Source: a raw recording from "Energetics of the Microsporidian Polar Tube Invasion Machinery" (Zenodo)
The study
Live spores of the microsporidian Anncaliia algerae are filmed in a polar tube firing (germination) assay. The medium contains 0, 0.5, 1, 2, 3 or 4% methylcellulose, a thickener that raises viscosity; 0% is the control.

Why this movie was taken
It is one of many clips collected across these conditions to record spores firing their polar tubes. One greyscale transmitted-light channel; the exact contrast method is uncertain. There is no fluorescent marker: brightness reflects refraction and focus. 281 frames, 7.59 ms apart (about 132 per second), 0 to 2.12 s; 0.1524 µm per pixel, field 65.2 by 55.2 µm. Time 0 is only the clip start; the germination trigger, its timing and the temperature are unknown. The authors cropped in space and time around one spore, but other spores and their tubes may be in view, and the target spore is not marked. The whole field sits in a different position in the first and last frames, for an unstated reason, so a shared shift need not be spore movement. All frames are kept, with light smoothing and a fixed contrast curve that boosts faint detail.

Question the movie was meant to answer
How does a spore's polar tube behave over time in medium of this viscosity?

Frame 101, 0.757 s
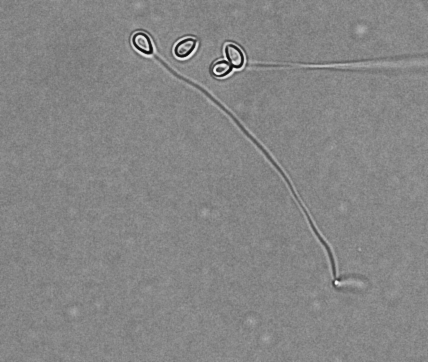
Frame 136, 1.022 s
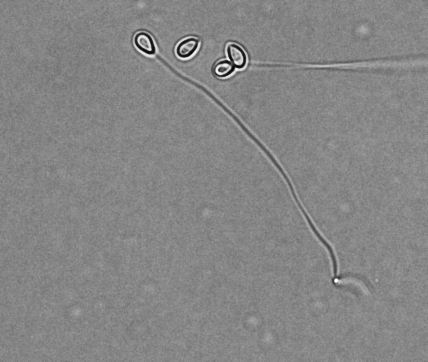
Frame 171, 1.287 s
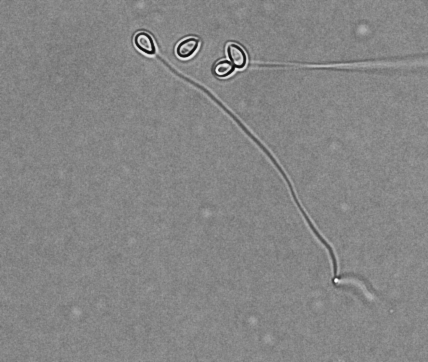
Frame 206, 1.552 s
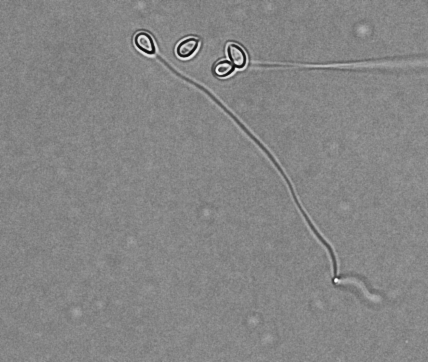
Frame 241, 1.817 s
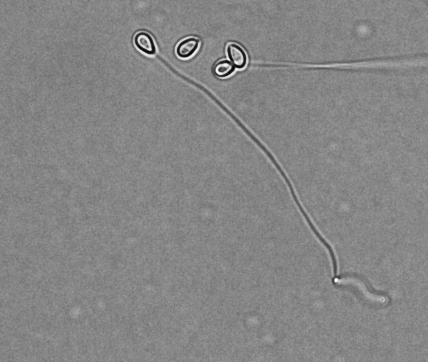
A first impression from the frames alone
The wait before discharge is not static: the tip creeps at a few µm/s until it opens, perhaps a timer set by the last stored tube. Seen: after fast extension near 250 µm/s, the far stretch keeps gaining projected length at about 2–5 µm/s for roughly 0.8–1 s, adds a new shallow bend beyond stationary older ones, and the droplet appears with no clear halt first. Established: a static phase between elongation and cargo emergence is described for this species. Inference: creep with no clear decline does not look like simple decay of pressure. It suggests a second, slow regime of eversion, limited for instance by dense cargo pressing into the tube or by friction. Discharge would follow when the last tube everts, so the delay would equal leftover length divided by creep speed. That would make the delay a mechanical result rather than a separate trigger.

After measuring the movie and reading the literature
Polar tube creeps before releasing its cargo
In 2 of 6 films of a microsporidian spore firing its polar tube, the tip could be measured during the wait before cargo release, and in both it kept creeping forward (about 4 and 7 micrometres per second, seen in projection) for much of a wait that is described as static.

A microsporidian spore infects by turning its polar tube inside out and firing it across tens of micrometres. Published work on Anncaliia algerae describes elongation, a static phase at maximum length (790±360 ms) and cargo emergence. Is the tip really static in the wait?

What could not be tested comes first. True three-dimensional length, leftover tube inside the spore, and cargo position are invisible here. Only 2 of 6 movies allowed measurement, so neither the effect of viscosity nor any relation between delay and creep speed can be judged.

Seen: after registering the field, the tip of the defocused end stretch advanced from 5.3 µm at frame 116 to 8.6 µm at frame 244, about 3.6 µm/s. Three thresholds scaled to local brightness agree, and a line fits as well as decaying curves, though windows vary from 2.0 to 4.8 µm/s. From frame 145 the proximal tube and turn shift no more than about 0.035 µm while a new bend forms beyond older ones. In the 0% control, spore 14, the tip advances about 7 µm/s over frames 112–163 with old bends almost fixed, and the droplet is out by frame 166. So thickener is not required. In 1% spore 8 slow advance is visible but not measured. Three movies could not be scored and might hold static tips.

Against the first reading: a ring marking the tip moves only about 0.1 µm between frames 228 and 242, just before the droplet at 244–245. Projected creep nearly stops, or turns along the optical axis. The control slows from about 9 to about 5 µm/s at two thresholds, so one decelerating extension is not excluded. The tube was still settling before frame 130.

Could projection produce this? Speeds are certainly biased, since both ends are tilted and out of focus. New bends appearing beyond fixed old ones are hard to get from tilt alone, but contour length was not measured.

Untested inference: that the added length is everting tube, what slows it, and that release waits for the last stored tube. Printed alternatives are delayed opening of a closed tip and spore buckling or bubbles.

The nearest paper opened, PMC7526891, reports stasis and fits a sigmoid; the source paper does likewise. What remains new is modest: a measured slow tip advance during the wait in two spores. Their raw length plots, and Frixione 1992, were not available and may already show it. Labelled-tube or three-dimensional tracking in many spores would decide.

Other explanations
1) Projection or tilt: a stretch already extended along the optical axis swings into the plane. For: strong defocus, refractile axial turn, changing tip focus, in both measured spores. Against: old bends stay nearly fixed while new ones appear beyond. About 12% as the whole cause; it certainly biases the speeds.
2) Brightness or threshold artefact: ridge contrast rises from 18 to 52 here. Against: half-maximum tracking, visible new bends. It explains part of the last 0.3 µm. The control's thresholds were not brightness-normalised. About 3% as the whole cause.
3) Drift or whole-tube sliding: proximal tube and turn shift ≤0.035 µm from frame 145. Contributes before frame 130. About 2%.
4) One decelerating extension with falling drive, no second regime. For: the control's slowing; rapid slowing just before frame 115. Against: about constant speed for 1 s here. About 50%, not excluded (overlaps with true growth).
5) Stretching or swelling of the wall as cargo arrives. Against: should move old bends. About 8%.
6) Release set by a separate event (tip opening; spore buckling or bubble formation, as the source paper proposes), creep incidental. Not excluded, about 60% against 15–20% for the timer.

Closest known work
Nearest: PMC7526891 (Jaroenlak 2020, opened in part). Same species and assay type; phase 2 is 'fully extended and remains static at its maximum length' for 790±360 ms; sigmoid fit; nuclei enter before full extension and pause. Left as new: a measured few-µm/s tip advance inside that wait, in 2 spores.
PMC10942582 (source paper, opened in part): same assay and phases; no slow advance in the passages read.
PMC10931468 (Vairimorpha necatrix, opened in part): elongation, stasis, then shortening; other species.
PMC10381864 (review, opened in part): repeats the static phase and cites Frixione 1992 for a closed end whose delayed opening causes the nuclear pause, the nearest form of the interpretation; no creep rate or leftover-length relation in the passages read. Frixione 1992 was not available and may describe late slow extension.

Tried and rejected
First fixed-threshold tip trace is invalid before about frame 109 (its 36 µm/s for frames 101–115 is partly a detector jump), so 101–115 is not used. First control trace locked on a dark band beside the refractile spot and was replaced by detection from outside inward. In the control the highest threshold gives uneven windows (5.7, 11.4, 3.6, 3.5±2.2 µm/s), so its time course is less certain than its mean (7.1–7.2). Ring tracking before frame 228 jumps between two matches and is not used. The proximal contour (about 41 µm) came from a path whose start missed the spore, so percentages of total length are not claimed. Fast extension near 250 µm/s was not re-measured. Comparison across viscosity and delay-versus-speed scaling were not possible. The clips are cropped by the authors around firing spores, so the 6 movies are not a random sample.

